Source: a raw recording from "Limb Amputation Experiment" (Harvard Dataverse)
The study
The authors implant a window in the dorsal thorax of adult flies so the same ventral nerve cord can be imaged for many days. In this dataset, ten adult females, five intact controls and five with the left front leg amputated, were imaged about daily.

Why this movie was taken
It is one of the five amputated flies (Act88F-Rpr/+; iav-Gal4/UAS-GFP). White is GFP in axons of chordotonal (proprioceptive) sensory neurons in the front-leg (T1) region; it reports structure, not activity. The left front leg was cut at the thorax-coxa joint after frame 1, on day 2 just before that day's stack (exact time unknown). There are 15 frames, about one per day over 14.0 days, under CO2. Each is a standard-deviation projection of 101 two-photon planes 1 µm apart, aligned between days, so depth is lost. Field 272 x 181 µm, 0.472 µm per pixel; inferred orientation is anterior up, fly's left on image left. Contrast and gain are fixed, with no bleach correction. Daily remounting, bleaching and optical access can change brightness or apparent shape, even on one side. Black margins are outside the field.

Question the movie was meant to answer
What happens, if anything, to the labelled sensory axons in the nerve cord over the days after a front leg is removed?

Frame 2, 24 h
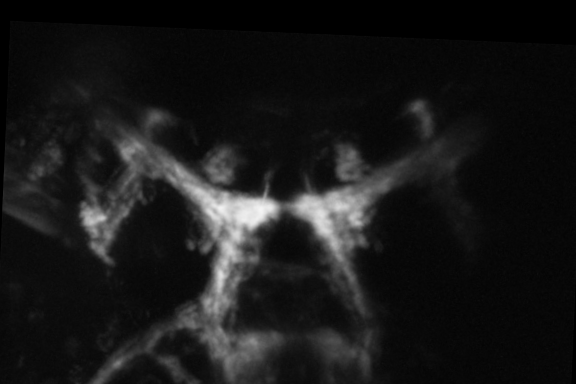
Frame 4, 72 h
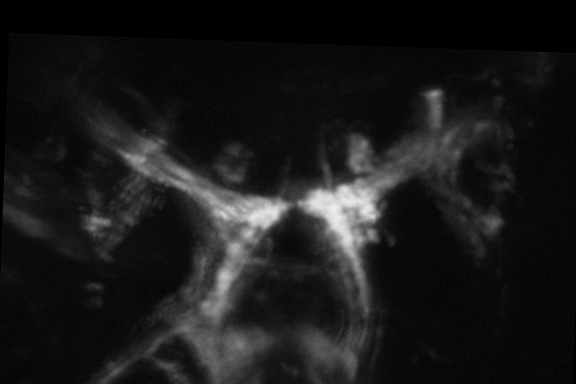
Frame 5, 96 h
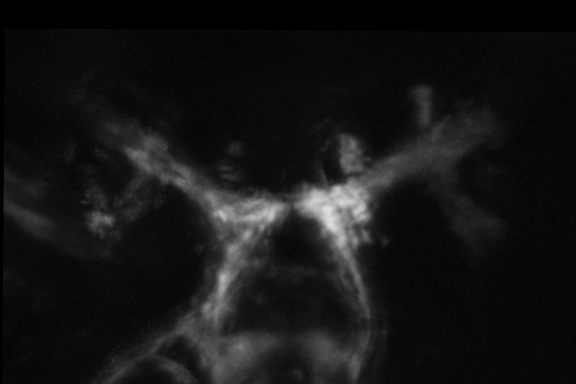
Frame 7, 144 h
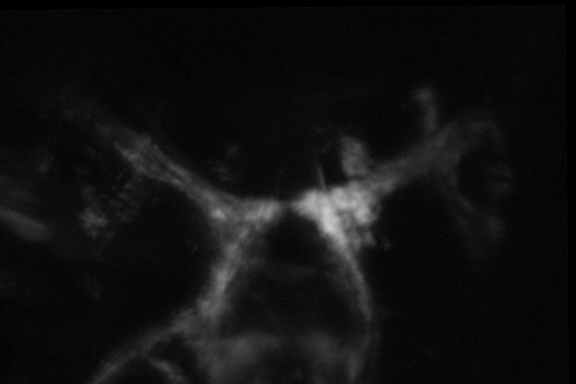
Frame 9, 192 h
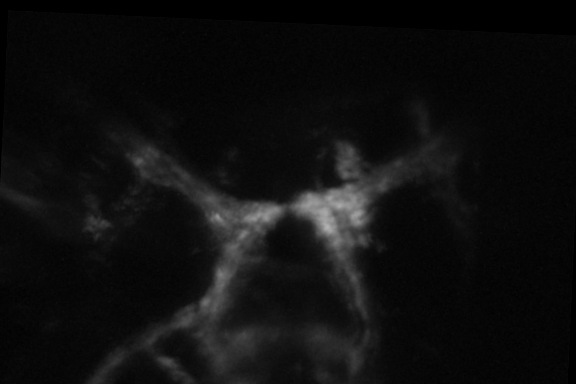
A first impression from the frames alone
Much of the left projection outlasts front-leg removal by about 13 days. Seen: the left bundle reaches the midline without a gap in every frame to 336 h, and the left terminal band changes little from 144 h. Known: front-leg taste axons cut in a similar way leave this neuromere within about two days [PMC5565368]. Inference: the remnant could be uncut chordotonal axons from outside the leg, unusually durable severed axons, or GFP-filled debris that glia failed to clear. Its constancy suggests a separate persistent population more than the tail of a slow decay.

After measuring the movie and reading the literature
A faint left nerve-cord bundle outlasts leg amputation
After a fly's left front leg is cut off, most of the labelled sensory signal on that side fades within about a week, but in all four amputated flies examined a much dimmer, still fibrous strand stays visible for the remaining days, most simply because some labelled axons there come from body parts that were not cut.

When a fly's front leg is cut off, its sensory axons lose their cell bodies and should degenerate in the nerve cord. The test that would settle what remains, tracing or leg-only labelling, cannot be run on these movies, so the source of the strand is untested.

What is seen: a left strand reaches the midline in every frame of LR_fly4 and persists in 4 of 4 amputated flies opened. It is small. In LR_fly4 the bundle ends at 4% of its first-day signal and the medial band at 9%, while the uncut right medial band holds 33%. 'Much of the projection' is therefore too strong. Being unbroken proves little, because the granular claw-like arbor passes the same gap test.

The constancy argument is narrow. Relative to the right side, the LR_fly4 medial band levels off with 4 of 4 references, but its raw signal does not, and only 1 of 4 flies gives a clear plateau. The oblique bundle shows no preferred plateau in 3 of 4. An intact control shows a plateau in raw signal, so bleaching can imitate one.

A better separation comes from texture. The bundle keeps fibres along its length in 4 of 4 amputated flies. The claw-like arbor, probably pure front-leg, loses that order in 4 of 4, weakly in LR5, and in 0 of 2 controls. This argues against debris as the bundle's main content, although its outline adds to the index. It cannot distinguish spared axons from cut but surviving ones.

Spared axons are the best explanation, by inference. The longitudinal tract gains on the medial band in 4 of 4 amputated flies and 0 of 2 controls; against this, the uncut right tract gains more in LR2, and LR5 is unreliable. iav-GAL4 also labels the wing radius organ. The bundle's outer end suggests some laterally entering axons. The lateral-to-medial gradient is no evidence, as 2 of 2 controls share it.

Projection matters: standard-deviation projection loses depth, changes with background and optical access, and can overlay separate axons into one strand. It could alter brightness ratios and the apparent continuity; it is unlikely to create a sharp strand in four flies.

The nearest paper is the source, PMC9411199. It plots regional fluorescence to day 15, calls the decline heterogeneous, and offers both differing robustness and uncut middle- or hind-leg axons. Gr22c taste axons vanish in two days, but one sparse axon per leg is no clock for this bundle. What is left as new is the fibre-order measurement in four flies, which is modest.

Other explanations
1. Uncleared GFP debris from cut axons, about 15% as the main cause. For: the claw arbor still shows puncta on the last day in LR4 and LR3; bundle decay fits a simple exponential in 3 of 4; the late pattern is day-to-day stable in the claw arbor too (correlation 0.65-0.81, bundle 0.79-0.80), so stability does not exclude debris. Against: bundle fibre order is kept in 4 of 4. Debris probably contributes to the remaining signal in any case.
2. Cut axons that survive intact for two weeks, about 10%. For: preserved fibre order fits this as well as spared axons; the source paper raises differing robustness. Against: Gr22c front-leg taste axons are gone by 48 h unless Wlds is expressed; nothing here shows viability.
3. Incomplete amputation or retained leg-base tissue, about 5%. Against: repeats in 4 of 4; cannot be checked in the images.
4. Projection blur, autofluorescence or right-side axons as the whole cause, about 2%. Against: sharp strand far from the midline. Some blur and spill near the midline is likely.

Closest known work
PMC9411199 (opened), nearest: same data; reports loss, heterogeneity and the T2/T3 explanation. Left as new: only a descriptive measurement, that the bundle keeps fibre order while the claw arbor turns granular, and a reference-dependent medial plateau.
PMC5565368 (opened): front-leg Gr22c taste axons (one cell per leg), cut near the thorax, gone at 48 h, still present with Wlds or in draper mutants. Same injury and neuromere; much sparser neurons and membrane GFP, so not a direct clock.
PMC10227080 (opened): wing-nerve debris present at 2 days, gradually cleared by 5-10 days in controls; peripheral nerve, other neurons.
PMC12975126 (opened): iav-GAL4 labels the wing radius chordotonal organ, not the tegula one. Supports non-leg labelled axons, but does not place them in the T1 bundle.
PMC12048489 (opened): front-leg femoral chordotonal axon types, 5 club axons ascend to the brain; no injury.
PMC3847292 (opened, one passage): locust background, intersegmental projections only from organs at basal leg joints.
PMC10316460 (opened): no matching text.

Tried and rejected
Absence of a gap as evidence of living axons: rejected, the granular claw arbor passes the same test. Lateral-to-medial gradient as evidence of posterior input: rejected, present in 2 of 2 controls as L/mL 0.40 and 0.70, with possible midline spill. Day-to-day pattern stability: does not separate bundle, claw and controls (LR5 not tested). Plateau as a general result: rejected; raw LR4 signal favours simple decay (-4.0), LR5 reverses, and intact control 1 favours a plateau in raw signal (+6.4), so bleaching alone can produce one. Raw left/right bundle ratio: rejected, control 4 falls as well. Right oblique bundle as reference: varies up to 1.9-fold in LR2. LR5 frames 13 and 15 discounted for access loss. Literature searches found no direct report of persistent cut leg chordotonal axons beyond the source.

